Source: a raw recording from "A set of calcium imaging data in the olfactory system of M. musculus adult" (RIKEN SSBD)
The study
In vivo two-photon GCaMP imaging of sensory neurons, their axon terminals in glomeruli, and mitral/tufted cells in adult mice. The collection compares activity during nasal airflow (natural breathing, artificial sniffing or continuous flow) and during odors at several dilutions.

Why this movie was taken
It is one recording of many, with valeraldehyde 1:100000 under continuous airflow instead of sniff pulses (odor, dilution and airflow inferred from file labels). It shows olfactory bulb mitral/tufted cells, probably dendrites in glomeruli (inferred); the GCaMP variant is not recorded. Both panels show the same 509 x 24 µm strip. Top: gray fluorescence, fixed contrast, lightly smoothed. Bottom: dF/F against the mean of 41-46 s, blurred by 4 µm; black no change, red +30%, yellow +80%, white +150% or more, blue -25%, cyan -50%. Frames are 0.106 s apart, each the mean of 3 scans, covering 41.0-60.8 s of a 315 s recording. Stimulus times are not recorded; the first of six odor presentations is estimated at about 48 s from sampled trials of this series, and the odor may be pulsed. No motion or bleaching correction; detector offset not subtracted. It was not chosen for what it shows and may be uneventful.

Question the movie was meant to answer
Does fluorescence in the strip change around the estimated odor time under continuous airflow, and if so where, when and in which direction?

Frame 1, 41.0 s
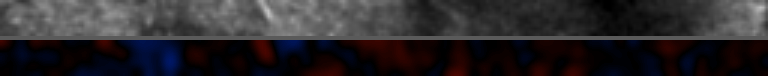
Mitral and tufted cells are the output neurons of the olfactory bulb. Each usually sends one apical dendrite into a single glomerulus, where its tuft receives glutamate from the axons of sensory neurons that share one odorant receptor. Periglomerular and short-axon cells inhibit this exchange, so an odor can raise calcium in some glomeruli and lower it in others. GCaMP reports that calcium, which enters through synaptic receptors and voltage-gated channels as the dendrites depolarise. In other work, sniffing packages this input into bursts, and airflow alone can drive some sensory neurons mechanically. Continuous flow removes the sniff pulses, so this recording tests whether dilute valeraldehyde still moves the output cells when its delivery lacks that rhythm.

The tissue is now in its pre-odor state, about 7 s before the estimated first presentation. Resting GCaMP fills broad, fine-grained patches of neuropil, probably dendritic tufts in neighbouring glomeruli, with a thin bright process that may be a dendrite; the dim stretches between them may be interglomerular tissue, weakly labelled glomeruli or vessel shadow. Calcium is near its reference level: small, weak rises and dips lie scattered without filling any whole patch, as expected from noise, slight motion or modest spontaneous activity. No coordinated glomerular response is visible.

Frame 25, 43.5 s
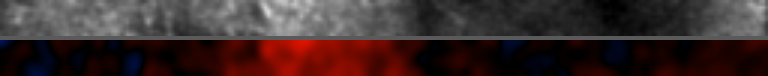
The dendrites in one glomerulus-sized patch of neuropil, beside the thin oblique process, have now raised their calcium together twice within about a second, well before the estimated odor time. Averaged over the patch, fluorescence climbs from about 11% below reference at 42.2 s to 20% above at 42.5 s, falls to 5% below at 43.1 s, and builds again over about 0.3 s to 17% above now, a little more in places. Each rise fills the patch and fades sharply where the dim tissue begins, while the other bright neuropil stays within about 6% of baseline. Landmarks hold their positions, so sideways motion is unlikely, though a small focus shift could add to it.

Tufts sharing a glomerulus are probably being depolarised together: in other work, sensory input, dendritic glutamate spillover and gap junctions synchronise sister mitral and tufted cells. The trigger could be spontaneous bursting or airflow-driven input; odor is possible only if the onset estimate is wrong. The patch's shared dips, to about 8-11% below reference at 41.2, 41.8 and 42.2 s, probably mark quiet between bursts rather than inhibition, because the reference average includes these bursts.

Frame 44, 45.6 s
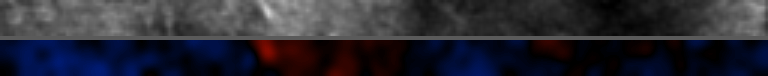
The dendrites of this one glomerulus-sized patch seem to fire in brief, repeated bursts rather than hold a sustained response. The 43.5 s rise is gone by 43.9 s, and the patch stays about 10% below reference at 44.1-44.4 s. It returns to about +17% at 44.6 s, dips again at 44.9 s, and is only slightly raised at 45.2-45.6 s, most clearly along the thin process. The full rises at 42.5, 43.5 and 44.6 s are a little over a second apart. The process brightens and fades with the patch, so it may be a dendrite sharing the same input.

The dim neuropil just across the border rises about 13% at 43.9 s, as the patch falls, which hints that the neighbouring tufts have their own timing. By 45.6 s the near-end bright neuropil is about 8% below reference, too mild and brief to call inhibition.

Spontaneous or airflow-driven input is plausible. In anesthetised rats a steady nasal airflow imposed no slow rhythm on the bulb (PMC3027679), and spontaneous firing of bulb neurons largely survived block of the olfactory nerve (PMC3166066), so bursting generated within the bulb needs no airflow rhythm. The fast swings and the process's changing sharpness still leave room for focus movement, but the separate timing next door argues against a uniform focus shift as the whole cause.

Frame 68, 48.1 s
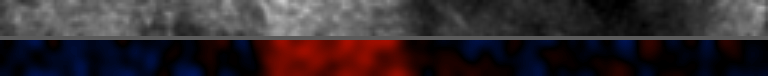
The tufts in the bursting glomerulus-sized patch have just raised calcium together again, in the third rise of this interval. The patch dips about 10% at 45.9 s, rises to 19% above reference at 46.3 s, as strongly as its earlier bursts, and falls to 9% below by 46.6 s. A smaller rise of about 10% follows at 46.9 s, then a second of mostly quiet before the patch stands about 14% above reference almost edge to edge at 48.1 s, while the other bright neuropil barely changes. That confinement fits shared synaptic drive within one glomerulus.

This rise coincides with the estimated odor time, but it is no larger than the earlier bursts, so it could be simply the next one. An odor response would need to outlast or exceed them.

The part of the dim neuropil next to the border rises about 15% at 47.0 s, just after the patch's 46.9 s peak, while the rest of the dim neuropil stays flat. These neighbouring tufts therefore burst too, sometimes near the patch's rise and sometimes, as at 43.9 s, as it falls, which suggests a separate small territory. The thin process was sharper at 45.6 s, when the patch was barely raised, than now, so its apparent co-activity may partly reflect focus; the uniform rise itself is harder to explain that way.

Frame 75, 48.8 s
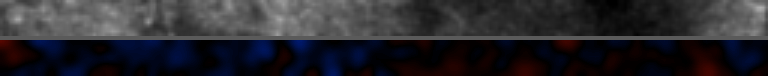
The glomerulus-sized patch ends its burst within about 0.3 s, so its tufts show no sustained odor response yet. Calcium is still raised across the patch at 48.2 s, though less so, then falls close to reference by 48.3 s. It sits roughly 8% below at 48.6-48.7 s and is recovering by 48.8 s. Spiking and synaptic input probably stopped abruptly, letting the dendrites clear calcium. The dip may simply be the quiet floor beneath a reference raised by earlier bursts; feedback inhibition from periglomerular cells could deepen it, but these frames cannot show that.

So rapid a fall requires a fast GCaMP variant, or some help from focus movement. The thin process is about as sharp at 48.4 s, after the patch has faded, as at the burst's peak, so focus loss alone is a poor explanation.

The dim neuropil next door stays within about 3% of reference through this burst. Its own earlier rises at 43.9 and 47.0 s therefore do not simply accompany every burst in the patch, in keeping with separate timing. The near-end bright neuropil dips about 6% at 48.7 s, no more than it has before, and has nearly recovered by 48.8 s.

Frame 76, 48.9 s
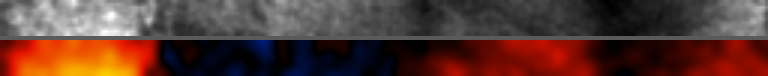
Tufts in a glomerulus-sized patch that had been quiet depolarise together, in what is probably the first odor response. Within one 0.1 s step, calcium in the bright neuropil at the near end of the strip jumps from about reference to roughly 50% above it, and to about 65% in the strongest parts, far beyond the middle patch's earlier bursts of 15-20%. The rise stops sharply at a second thin process that marks the near-end patch's inner border; the neuropil beyond it, including the bursting middle patch, stays at or slightly below reference. The dim neuropil beyond that and the far bright patch rise together by about 15-20%.

This patchwork fits sensory axons carrying different receptors: some glomeruli receive strong valeraldehyde-driven glutamate input, others little or none. Such a steep, shared onset suggests near-synchronous input. Focus shift or scattered light poorly explains strong and weak rises separated by unresponsive tissue.

The rise at 48.1 s was therefore probably another ongoing burst. Odor timing remains inferred, and one frame cannot show whether this activity lasts.

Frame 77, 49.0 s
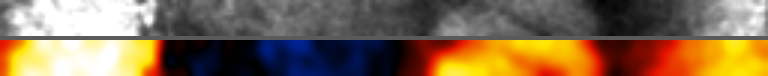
Tufts in the responding glomeruli keep depolarising together, so the activity is building through a second 0.1 s step. Calcium in the near-end patch climbs from about +50% to roughly +130%, with its brightest parts beyond the display's limit. The dim neuropil and far bright patch rise from 15-20% to roughly +60-80%. Their shared timing suggests that sensory axons of several receptor types are being recruited by one odor front, probably with dendritic spikes and NMDA-receptor calcium adding to the rise; GCaMP's lag means the calcium itself rose faster.

The dim neuropil now stands out as a rounded core next to the middle patch and an outer part, separated by a less responsive diagonal band, perhaps a vessel or boundary. It is therefore probably weakly labelled glomerular neuropil rather than interglomerular tissue, as I first allowed. Because only the core took part in the rise at 47.0 s, core and outer part may be two glomeruli that both receive this odor input.

The middle neuropil stays slightly below reference, with its dip of about 7% gathering in the bursting patch. Lateral inhibition by short-axon or periglomerular cells could do this, but the dip is no deeper than earlier quiet spells.

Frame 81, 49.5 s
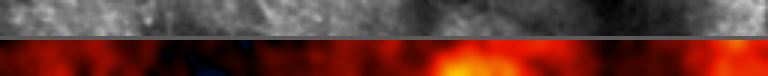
The first volley of the probable odor response is ending, and the glomeruli shut down at different speeds. The near-end tufts fall fastest: still near their peak at 49.2 s, they drop to about +70% at 49.3 s, +40% at 49.4 s and +15% now. The far patch peaks around 49.2 s and declines more slowly. The core of the dim neuropil holds roughly +100% until 49.3 s and remains the most active.

These staggered endings argue against a uniform focus shift. Sensory input probably ends sooner at the near end, or periglomerular feedback inhibition curtails it sooner; if the odor is pulsed, a pulse ending could contribute.

The middle patch is back at reference by 49.3 s and now rises about 12% across its width, somewhat more toward the dim neuropil. This could be the next ongoing burst, delayed odor input or rebound from inhibition. The oblique process also sharpens, so focus may contribute. This quick reversal leaves the lateral inhibition I suggested at 49.0 s unproven.

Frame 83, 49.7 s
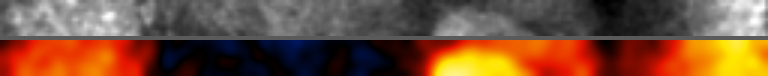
The responding glomeruli begin a second volley, about 0.75 s after the first, and the far patch leads. At 49.6 s its calcium has already turned upward, from about 33% to 41% above reference, while the core of the dim neuropil is still falling, to about +45%, and the near-end tufts remain at about +16%. By 49.7 s all are climbing: the core reaches roughly +90-100%, the far patch about +70% and the near end about +40%. A restart of the same glomeruli within 0.2 s suggests that shared sensory input has returned, through odor pulses if they were used or through bursting within the circuit during a steady odor. A one-step lead is small, but glutamate input to mitral and tufted cells does differ in latency between glomeruli (PMC8059884). The near end rises less steeply than at 48.9 s, perhaps from adaptation or lingering periglomerular inhibition.

The middle neuropil does not join: its small rise halves by 49.6 s and is gone as the others climb. Delayed odor input, which I offered at 49.5 s, now looks less likely. Alternation through lateral inhibition is possible, but the patch makes such swings without odor, and the oblique process blurs at the same moment, so focus movement could account for part of this mild fall.

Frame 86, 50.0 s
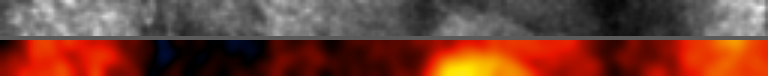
The second volley peaks at 49.8 s and is already waning by 50.0 s, so the output dendrites are answering the probable odor in brief repeated bursts despite the continuous airflow. The near-end tufts reach only about 55%, less than half their first peak, with the margin at the inner border weakening most, and they fall to roughly +30%. The core of the dim neuropil again peaks near +100%, and the far patch at about 80%, close to its first peak. In other work, successive inhalations of an odor bring adapting, facilitating or suppressed glutamate input in different glomeruli (PMC8059884), so the weaker repeat could arise in the sensory input itself; synaptic depression or periglomerular inhibition could also weaken it. The core still holds about +70%, while the far patch has dropped to about +43%. The core is again the slowest to shut down, so this looks like a stable difference between glomeruli.

The middle patch is about 4% below reference at 49.8 s and 6-9% above at 49.9-50.0 s. It is already rising while the core and far patch are near their peaks, and swings of this size occurred before the odor, so opposite timing through lateral inhibition is not supported by this small change.

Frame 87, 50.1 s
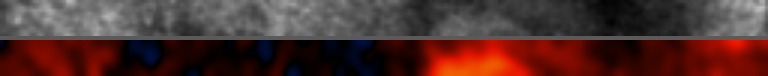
The output dendrites are shutting down the second volley within about 0.3 s of its peak, and again at different levels. In one 0.1 s step the near-end tufts fall from about +30% to +10%, the far patch from +43% to about +17%, and the core of the dim neuropil from +70% to about +42%, leaving it the most active. Glutamate release from sensory axons has probably dropped, so spiking stops and the dendrites clear calcium. The core's lingering activity may reflect longer sensory input or weaker periglomerular inhibition.

The middle patch now falls with the others, from about +9% back to reference. Its small rise thus ends without the neighbouring glomeruli restarting, which is further evidence that it does not simply alternate with them. The unresponsive neuropil between the near-end border and the oblique process does not dim in this step, so a uniform focus shift is not driving the fall.

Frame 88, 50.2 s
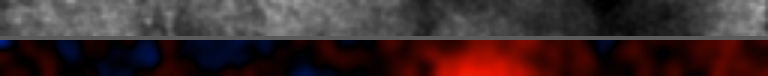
The near-end tufts have finished the second volley, while the core of the dim neuropil is still clearing calcium. The near end falls from about +10% to reference, with small dips toward its inner border, and the far patch eases from about +17% to +8%. The core drops from about +42% to +26% and contracts toward its centre.

The core has lost a similar fraction of its excess in each of the last two steps, about 40%, as expected if input has largely stopped and dendritic calcium and GCaMP are relaxing together. The near end loses a larger fraction per step, so residual glutamate input probably slows the core's decline, though GCaMP's slower decay from high calcium could contribute.

The middle patch is at or just above reference. The faint dips lie in the unresponsive neuropil between the near-end border and the oblique process, and are no larger than its usual noise. The oblique process remains blurred, so nothing here suggests a burst in its patch.

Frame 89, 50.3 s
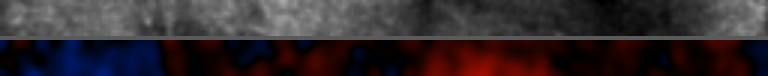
The near-end tufts have dipped briefly below their pre-odor calcium level as the second volley ends. The patch averages about 5% below reference, up to 9% in places, and the dip stops sharply at the thin process along its inner border, the same border that confined its odor responses. Periglomerular feedback could suppress glutamate release and ongoing spiking there, and after-hyperpolarisation of the output cells could add to it. However, the same patch sat about 6% low at 43.2 s and 9% low at 45.7 s, before any odor response, so this single-frame dip does not establish inhibition. The middle neuropil stays just above reference, which argues against uniform dimming.

The core falls from about +26% to +14%, again losing a similar fraction per step. That steady decay makes the residual input I suggested at 50.2 s less necessary: slower calcium clearance or GCaMP decay could suffice. The far patch is almost back to reference.

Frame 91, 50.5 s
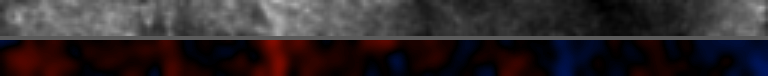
The core of the dim neuropil finishes clearing its odor-evoked calcium, so the second volley is now over in every responding glomerulus. The core falls from about +14% to +5% at 50.4 s and is at reference by 50.5 s, leaving no plateau that would suggest continued sensory input there. The far patch slips slightly below reference.

The near-end dip reverses within about 0.2 s, and those tufts now sit roughly 4% above reference. So brief and small a swing is within their ordinary variation, though short periglomerular inhibition followed by release would also fit. Repeating the earlier interval of about 0.75 s would bring a third volley about now, but the core and far patch have not restarted, so this small rise could be ongoing activity.

The oblique process at the edge of the middle patch brightens to about 10-14% as it sharpens for this one frame, while most of the surrounding tufts barely rise. A dendrite could be active alone, but focus movement is the likelier cause.

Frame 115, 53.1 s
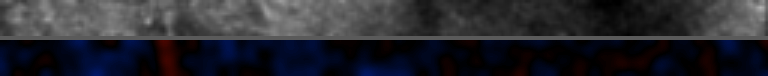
The responding glomeruli stay near rest for about 2.5 s, so the probable odor response amounts to two short volleys rather than sustained activity. No third volley appears in the core of the dim neuropil or the far patch, and the near-end rise at 50.5 s was not the start of one. Sensory input has probably fallen because the odor ended, though adaptation or periglomerular inhibition could also silence the tufts during a continuing odor.

The middle glomerulus-sized patch resumes its pre-odor kind of bursting. It rises about 17% edge to edge at 51.1 s, falls to 9% below reference at 51.4 s, rises 6% at 52.2 s, drops to 13% below at 52.5 s, and rises again to 12% above at 52.9 s. The larger rises match its pre-odor bursts, so the probable odor has left no lasting change in this activity. The oblique process is no sharper than usual at 51.1 and 52.9 s, so focus movement does not readily explain these two rises; the lows need no odor-evoked inhibition.

The core has its own rise of about 11% at 52.6 s, while the middle patch is low, and it is gone by 53.1 s. The near-end tufts dip about 7% at 53.0 s, and the far patch settles a few percent below reference from about 52 s, too mildly to separate inhibition from baseline drift.

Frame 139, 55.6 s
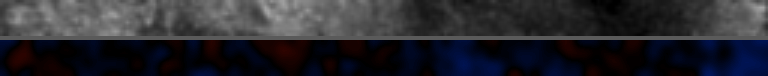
The middle glomerulus-sized patch keeps its ongoing fluctuation at a lower level, while the odor-responsive glomeruli stay near rest, so no third volley or late odor response appears. After a low of about 10% below reference at 53.3 s, the patch rises only about 5% at 53.9 s, drops to 11% below by 54.3 s, recovers almost to reference at 54.4-54.6 s, and is about 10% below again until 55.2 s. It then rises about 8% at 55.4 s and is near reference at 55.6 s. That fits weaker shared bursts, probably generated within the glomerulus, with longer pauses in firing. The lows match its earlier quiet floor, so inhibition is not required.

The core of the dim neuropil has its own brief rise, about 10% at 55.0 s, while the middle patch is low, after lying about 11% below reference at 54.2 s together with the patch. The two territories thus follow no fixed alternation. The oblique process sharpens at 53.9 and 55.6 s, though the patch is barely raised then, so some focus movement continues. The far patch stays about 4% below reference throughout, which looks like slow drift of the baseline rather than a timed response. The near-end tufts rise no more than about 7%, at 53.3 s.

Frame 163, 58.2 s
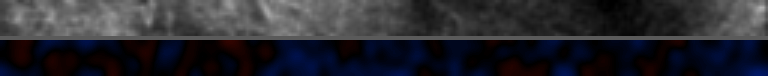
The odor-responsive glomeruli show only weak, brief activity, with no third volley. The part of the dim neuropil next to the middle patch rises about 10% at 56.0 s, is back at or below reference at 56.5 s, and rises about 8% at 57.3 s. Both rises are far below its odor peaks of about 100%, and the far patch does not join, so local ongoing activity is likelier than renewed odor drive.

The middle patch rises only about 5-6%, at 55.8, 56.6 and 57.5 s, and between the last two falls to about 16% below reference at 57.1 s, its deepest low so far. Most of the strip dims slightly as that fall begins at 56.9 s, so it probably combines a pause in firing with some focus movement. The core's 57.3 s rise comes while the patch is recovering from this low, its 56.0 s rise just after a small patch rise, so the two keep no fixed phase.

The near-end tufts rise about 3% at 57.3 s and the neuropil between them and the oblique process about 4% at 57.7 s, both little above noise. By 58.2 s all regions are near rest.

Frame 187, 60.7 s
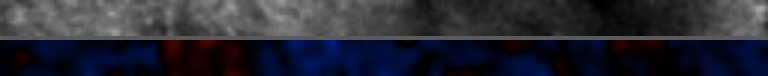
The odor-responsive glomeruli stay near rest, while small, brief fluctuations continue in separate territories. The middle patch is about 14% below reference at 58.6 s, rises to about 7% above, almost edge to edge, at 59.0 s, is 8% low by 59.3 s, falls to 14% below at 60.0 s and recovers to a few percent above by 60.2-60.5 s, probably weak shared bursts separated by pauses. The core of the dim neuropil rises 10% at 58.4 s and 12% at 60.4 s on its own schedule. The near-end tufts rise only about 4% at 59.0 s. The neuropil between their border and the oblique process rises about 6% at 59.5 s, while the near end is slightly low; its small swings are shared across its width, so it may be a separate, odor-unresponsive glomerulus. The oblique process sharpens at 59.0 and 60.3 s, when the middle patch is higher, but also at 59.6 s, when it is not, so focus movement may contribute without following the patch throughout. The far patch sits about 5% below reference, continuing its slow decline.

Under continuous airflow, then, the clear change is two short volleys at 48.9-50.5 s: strong increases in the near-end, dim and far glomeruli, with no convincing inhibition in the middle one. Dilute valeraldehyde is the likely cause, but one presentation without recorded stimulus times cannot prove it.

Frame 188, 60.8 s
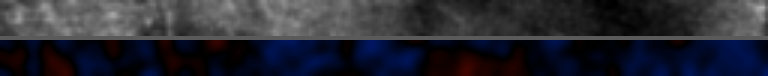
The output dendrites stay near rest as the movie ends, with no renewed volley. The part of the dim neuropil next to the middle patch goes from about reference to about 4% above it. This is the same region that rose briefly at 56.0, 57.3, 58.4 and 60.4 s, but this step is within its ordinary noise and far below the odor peaks. The far patch stays about 6% low, as it has for several seconds, and a single final frame cannot separate a small burst from noise.

The neuropil between the near-end border and the oblique process is back at reference after a rise of about 2% at 60.7 s, too small to count as an event. The middle patch remains about 5% low, and the oblique process is blurred with it.

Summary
Mitral and tufted cells receive glutamate from sensory axons through dendritic tufts in glomeruli, while local interneurons limit that input. GCaMP reports the dendrites' calcium. Before the estimated odor time, the middle glomerulus-sized patch rose repeatedly by about 15-20% (42.5, 43.5, 44.6, 46.3 and 48.1 s), probably ongoing bursts with some focus movement, and the core of the dim neuropil made smaller rises of its own (about 13-15% at 43.9 and 47.0 s). At 48.9 s the near-end tufts jumped about 50%, while the dim and far neuropil rose 15-20%; all climbed further at 49.0 s, and the middle stayed near or slightly below reference. That volley faded unevenly by 49.6 s, when the far patch had already turned upward again. By 49.7 s all were climbing; the second volley peaked at 49.8 s and cleared by 50.5 s, with the core outlasting the near end. Afterwards the middle patch kept bursting (17% at 51.1 s, 12% at 52.9 s, then weaker) and only small local fluctuations continued to 60.8 s.

The near-end response stops at a thin process along its inner border. The neuropil between that border and the oblique process beside the middle patch did not respond.

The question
The movie answers partly. Fluorescence clearly rises just after the estimated odor time, in the near-end, dim and far neuropil but not convincingly in the middle. The first volley starts at 48.9 s and builds at 49.0 s; the second runs from 49.6-49.7 to 50.5 s. Decreases of about 5-7% in the middle and near-end patches are no deeper than ordinary fluctuations or possible focus shifts, so inhibition is not established; the far patch's later slide to about 5% below reference is gradual enough to be baseline drift. Without recorded stimulus times, repeats or a clean-air control, valeraldehyde is a likely but unproven cause, and no comparison with sniff pulses is possible here.

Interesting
1. The near-end tufts weaken on repetition, from about 130% to 55%, while the core again reaches about 100% and the far patch about 80%. Sensory adaptation or presynaptic inhibition may differ between glomeruli; in other work, glutamate input adapts or facilitates differently between glomeruli (PMC8059884). I am fairly sure of the difference, as comparing each patch with itself limits the unsubtracted offset's effect, and display clipping could only understate the first peak. Test: paired odor pulses while imaging sensory terminals, with and without GABA-B block.

2. The core shuts down more slowly after both volleys. Prolonged input, weaker inhibition or slower calcium clearance could explain this. I am fairly sure of the pattern, not the cause. Test: glutamate-sensor or voltage imaging alongside calcium imaging.

3. The middle patch fluctuates edge to edge before and after the probable odor response, and the core fluctuates separately from both it and the outer dim neuropil, suggesting bursting confined to single glomeruli. In rats, spontaneous firing of bulb neurons largely survives block of the olfactory nerve (PMC3166066), so this may be generated within the bulb. My confidence is moderate: the oblique process often sharpens with the middle patch, so focus movement may contribute, but several bursts come without that sharpening and structures elsewhere do not follow consistently. Test: multi-plane imaging with a calcium-insensitive marker and a breathing record, with airflow on, off and the nostril blocked.

